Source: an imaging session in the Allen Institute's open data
# Noradrenaline axons in motor cortex follow signs of movement more closely than the task

A mouse is waiting for a water spout, and one neuron in its motor cortex sets how fast the spout approaches. Among that neuron's neighbours run axons from the locus coeruleus, the small brainstem nucleus that supplies the cortex with noradrenaline. Noradrenaline can promote plasticity, so these axons are candidates for telling the circuit when it has done the right thing.

In this session they did respond to water. But they responded nearly as strongly to a first lick that brought none, and to small jolts of the brain that probably mark fidgets. The tone that opened each trial barely moved them. The neuron in control of the spout was slightly quieter when the axons were active, and it showed no sign of learning, although the mouse collected water on nine trials in ten.

## The circuit and the experiment

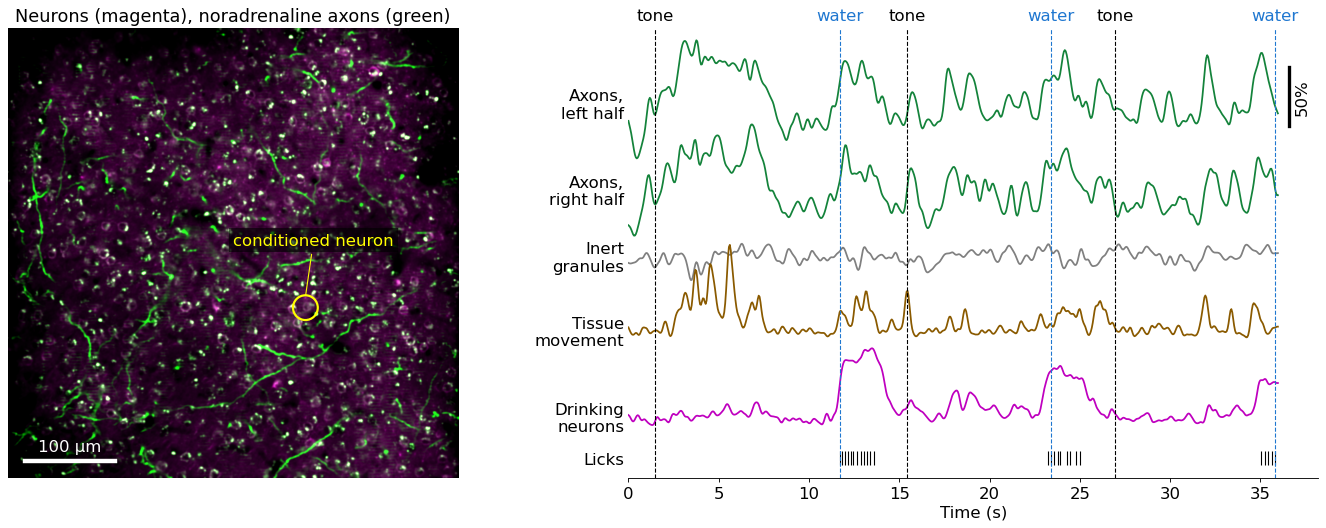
The animal was a six-month-old female, head-fixed and water-restricted. The field, at left above, covered half a millimetre square of primary motor cortex, 197 µm deep in layer 2/3. Its 220 identified neurons carried the red calcium indicator jRGECO1a, which in this mouse line labels mainly excitatory cells. Noradrenergic axons carried a green indicator, jGCaMP8s, from a virus aimed at the locus coeruleus. Both colours were imaged 19 times a second. Responses below are percentage changes in brightness. An axonal "burst" is a brief rise in calcium, which stands in for spikes and does not measure transmitter release.

The white specks in the picture are granules that glow in both colours, probably age pigment. They should not report activity, so they show how much of a signal could come from tissue shifting in and out of focus.

Each trial began with the spout withdrawing and a tone. Whenever the chosen cell, the conditioned neuron, was brighter than a threshold, the spout advanced. If it arrived within ten seconds, a lick released water, and the next trial waited until the cell had fallen below threshold. The main run lasted 19 minutes, and the spout arrived on 106 of 115 trials. A shorter first run, begun 50 minutes earlier with a different conditioned neuron, left traces from 40 cells. Those cells, but not the axons, were also followed for 17 minutes outside the task. The mouse's training history is not recorded, but she licked in advance of the spout's arrival from the first trials and evidently knew the routine.

Licks registered only when the tongue touched the spout, so any made while it was out of reach went unseen. No video or pupil record was available.

## The axons burst together, even while the mouse waits

The traces beside the picture show axons in the left and right halves of the field rising and falling almost as one. During the 457 seconds in which the mouse was waiting and no licks registered, the two halves correlated at 0.80. This waiting time was busy. It held 197 bursts of at least 20%, or 26 a minute, against 22 such excursions in all in the granules. Bursts picked out in one half of the field were about 24% high in the other, so they were not local noise.

The bursts had a loose rhythm. The shared signal tended to recur after 1.75 seconds, an interval that was nearly the same in odd and even trials, and early and late in the run. The echo was faint, a correlation of 0.11, but the movement of the tissue had no matching peak.

Distant noradrenergic axons are known to share a strong common signal (Collins and colleagues, eLife, 2023). Here some of the segments may also be branches of the same few cells. The spacing could come from the locus coeruleus itself, whose neurons inhibit themselves and one another after firing. That mechanism is well established, but its part in this rhythm is a guess. Either way, the cortex received a fresh pulse of axonal activity every couple of seconds while the mouse waited.

## Small jolts recruit the axons, and the tone hardly does

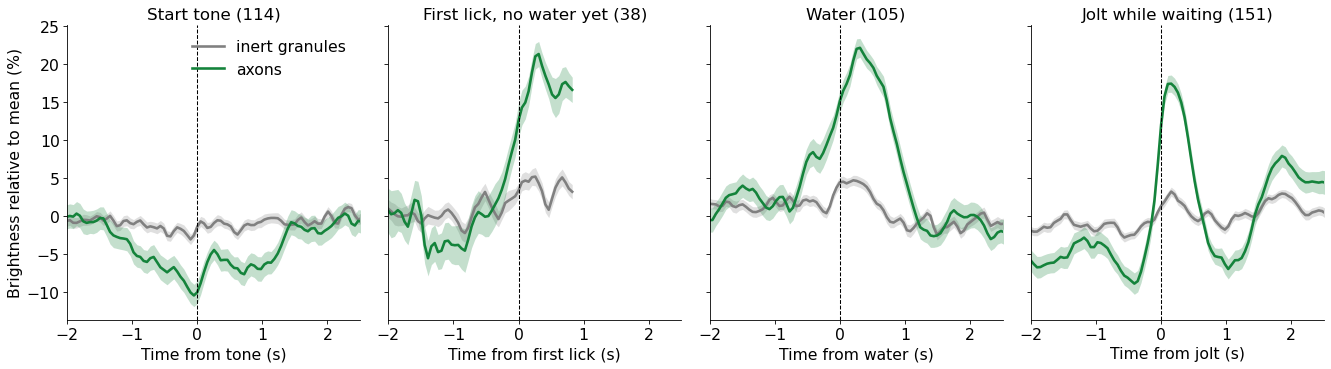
About 20 times a minute during the wait, the brain jolted by a micrometre or two. Such jolts usually come from the animal moving its jaw, face or body. After the 151 jolts the axons brightened by 19% on average (right-hand panel; shading is standard error). The response lasted about half a second, and it was just as large for the 57 jolts that fell more than three seconds from any recorded lick. Four jolts in five pushed the tissue the same way as licking did, and these carried the response; the rest drew no reliable rise. Many may therefore have been mouth movements, including licks at a spout still out of reach.

Movement of the tissue predicted 42% of the variation in the axon signal on held-out trials. Tones, licks and water together predicted 19%, and adding them to movement raised the total only to 48%.

A signal that follows tissue movement in one direction could simply be an optical artefact, but several things argue against that. The granules changed by only 3% at the same jolts. The axons peaked 0.15 seconds after the jolt and outlasted it, as calcium would. A 12% rise remained after allowing for the tissue's position and focus. And 15 of the 17 best-measured axon segments brightened reliably while none dimmed, whereas a change of focus should favour some and penalise others. Movement was not the whole story either: 44% of the waiting bursts had no clear jolt within half a second.

The tone arrived when the axons were at their quietest. Together with the spout's withdrawal just before it, it produced a blip of 4% (95% confidence interval 1 to 7%), and through the following second they remained 6% below their average. The onset of the spout's forward movement after a pause drew no detectable response.

Noradrenergic axons in cortex are known to track whisker movement, walking and pupil size (Collins and colleagues). The likely mechanism here is that the circuits that launch a movement also excite the locus coeruleus, or that both follow a brief rise in arousal. Without video the two cannot be separated. The tone may be weak because it is familiar and demands no immediate action.

## The first lick and the water each evoke a burst

Water came with a large burst. The axons peaked 0.3 seconds after delivery, 22% above their average, and over the burst they were 27% brighter than in the lull before the tone. They rose on 100 of 104 trials and in 16 of the 17 segments. The granules rose by 5% when pooled. Some single granules swung by 20% or more as the focus shifted, but they split evenly, with 96 of 186 brightening.

Much of this apparent reward response did not need water. On 38 trials the mouse began licking at least 0.8 seconds early, and her first dry lick brought a 20% rise that was already under way when the tongue touched the spout. Measured from the same lull before the tone, it was as large as the burst at water.

Water, or the click of its valve, still added something. When it arrived a second or more into a bout of licking, the axons climbed a further 10% (interval 5 to 15%, 34 trials). Dry licks in mid-bout added 0.5%. Licking quickened when the water came, but the extra burst survived allowance for licks and tissue movement. Then it ended early. Between 1 and 1.5 seconds after delivery the axons were back at their average, while the mouse was still licking four times a second.

The burst did not reflect how hard the water was to get. Over four blocks of rising difficulty it measured 25, 28, 29 and 24%, and it was unrelated to the length of the wait (rank correlation −0.06). The nine time-outs produced no burst.

These axons seem to mark the start of an action, and a change within it, more than its continuation. They are known to behave similarly in running mice, rising at the onset and fading during the bout (Jordan and Keller, eLife, 2023). That study also found that they signal prediction errors. This session is a weak test of that idea, because the spout's approach always announced the water.

## The local neurons lay out drinking as a two-second sequence

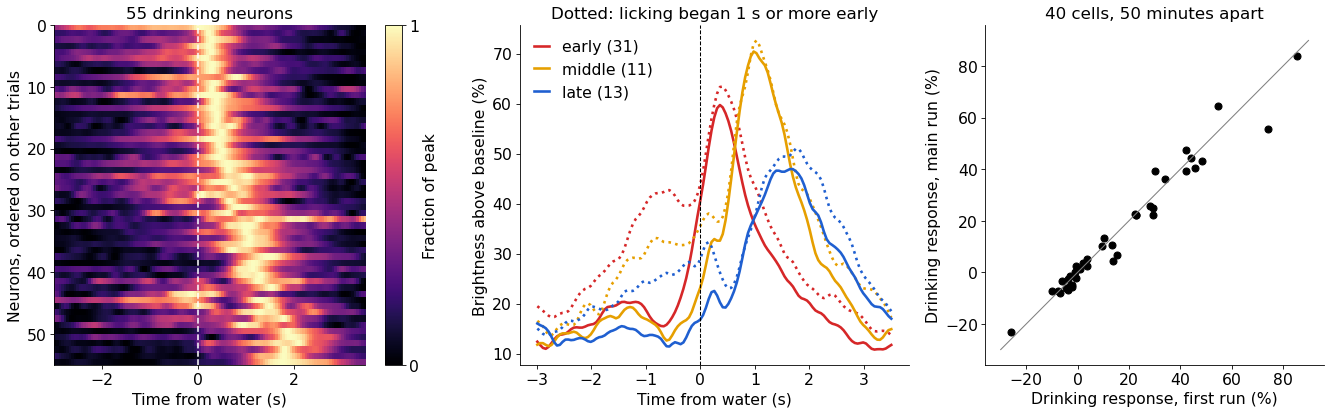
The cortical neurons responded far more to drinking than to the start of a trial. Comparing the two seconds after water with the two after the tone, 80 of the 220 were more active and 65 less, where chance would give about two in all. Small changes could reflect shifts of focus, but the large ones were lopsided. Fifty-five neurons, a quarter of the population, rose by more than 10%, and only 11 fell that far. These counts barely depended on the correction for background glow. By contrast, no more than a handful rose by 10% at the tone.

The 55 drinking neurons took turns, with peaks from 0.1 to 2.1 seconds after water (left panel). Each kept its place, its peak differing by a median of 0.1 seconds between odd and even trials. Neighbours were no closer in timing than distant cells.

The sequence was timed from the water. When licking began a median of 1.5 seconds before delivery instead of 0.2, the median shift in the peaks was zero (middle panel). Dry licking did raise activity, mostly at the front of the sequence: it recruited 24 of the 31 early cells and only 3 of the 13 late ones. The full progression waited for the drop.

The pattern was also stable. Across the 40 cells followed in both runs, drinking responses correlated at 0.98 (right panel), despite the change of conditioned neuron. The drinking cells among them also rose together outside the task. Within the main run the group's response grew modestly, from 24% to 31% above its waiting level.

The sequence probably follows the stages of consumption, from reaching with the tongue through lapping to swallowing and stopping. It would then reflect motor commands and sensation from the mouth, and need not encode reward value. The late cells peaked after the noradrenergic burst had ended, so they did not simply mirror it.

## Axon bursts accompany a shift between two groups of neurons

The axons did not go with a general rise in cortical activity. At jolts, the diffuse red glow of the surrounding dendrites and axons changed by 0.0%. Instead, neurons divided. During waiting, with average task responses set aside, 50 rose and fell with the noradrenergic axons and 46 did the opposite. Correlations ranged from −0.17 to 0.41 and were weak for most cells.

The division was largely the one seen during drinking. The more a neuron was excited by drinking, the more it followed the axons when there was nothing to drink (rank correlation 0.71). Leakage between the two colours does not explain this, because axons on the far side of the field gave the same result. Allowing for tissue movement reduced the two groups to 33 and 28 cells.

The drinking neurons were more selective than the axons. The axons responded similarly to a first dry lick and to a jolt, at 20% and 19%. The drinking neurons gave 17% and 7%.

The conditioned neuron belonged to the opposing group. It dimmed by 5% at jolts and correlated slightly negatively with the axons (−0.09). It produced 43 calcium transients in the two seconds after tones and only 14 in the two seconds after water. Its own transients were not followed by a reliable axon response.

The simplest explanation is shared input. A movement, perhaps an unseen lick, would engage both the locus coeruleus and the mouth-related cells of the cortex, and those cells would suppress their neighbours through local inhibition. Nothing here shows that noradrenaline caused either change.

## The conditioned neuron succeeded without learning

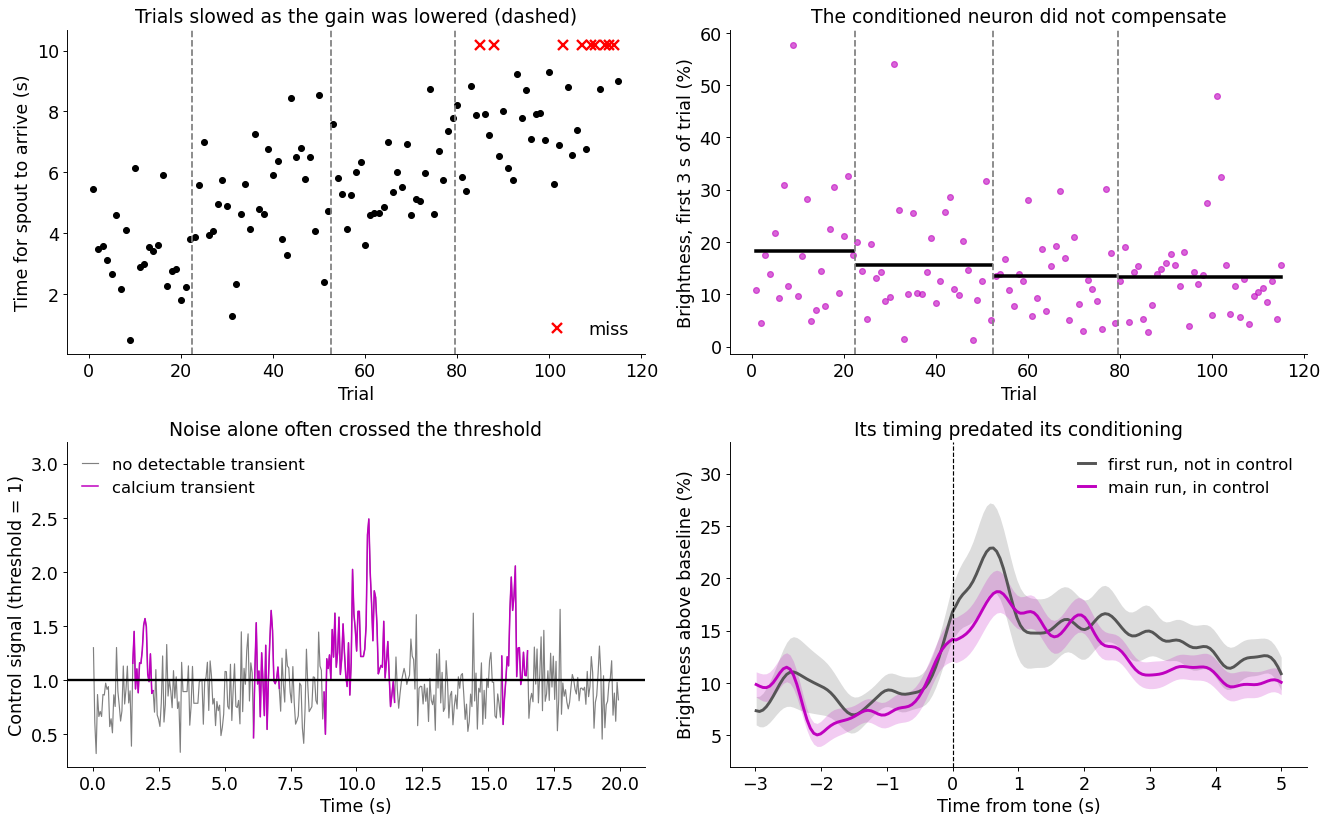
The gain linking the neuron to the spout was lowered three times, ending at 43% of its starting setting. To keep pace, the neuron would have had to become more active, and it did not. Its brightness in the first three seconds of a trial averaged 18, 16, 14 and 13% above baseline across the four blocks, a decline too small to be sure of. Its transients went from about eight a minute to six. Median trial time lengthened from 3.3 to 8.0 seconds, and all nine misses fell in the last block (top panels). A 7% fading of the cell's resting fluorescence probably added to the slowing.

The neuron looked well suited to the task, with one of the largest rises at trial start among the 220 cells. But it had that rise already in the first run, when it controlled nothing: 11% then and 9% in the main run (bottom right). The rise began before the tone, which suggests release from suppression as drinking ended, or anticipation of a predictable trial. The cell that controlled the first run did not increase its activity either.

The mouse kept succeeding largely because the threshold sat inside the measurement noise (bottom left). With no detectable transient, 30% of frames still crossed it. Detectable transients supplied only about 40% of the drive to the spout, and 38 of the 106 arrivals happened without one. An approximate replay of the control rule gave 99 successes with the real signal, 97 with the signal shifted in time and 86 with the transients removed. Small undetected spikes may account for some of the rest, but the spout behaved much like a noisy timer.

This differs from the usual outcome. Averaged over ten mice in this task, conditioned neurons roughly doubled their response within 40 trials and moved the spout in brief bursts (Daie and colleagues, bioRxiv preprint, 2026). The threshold alone does not explain the difference, because there, as here, it lay at the cell's median brightness outside the task. But that study used a different indicator and chose cells with little response at trial start. One guess is that this cell's transients stood too little above the noise for water to depend on them, leaving little to learn from.

## What this suggests

In one field of one mouse, the noradrenergic input to motor cortex was a shared, frequent, half-second signal tied to the onset of licking and to jolts that probably mark other movements, with an extra component at water. The neurons it ran among were more selective, and their dominant pattern was a stable drinking sequence.

Other work shows that stimulating these axons can speed plasticity in visual cortex (Jordan and Keller). If natural bursts do the same here, those at reward would have had to compete with nearly two waiting bursts per trial. They would also have found the drinking neurons active and the conditioned neuron suppressed. One guess is that a cell is easier to condition when it is active along with the movements that recruit noradrenaline. This session cannot test that, because water depended so little on the cell's transients. The test would be to condition cells from each of the two groups, with a threshold that only real transients can cross.

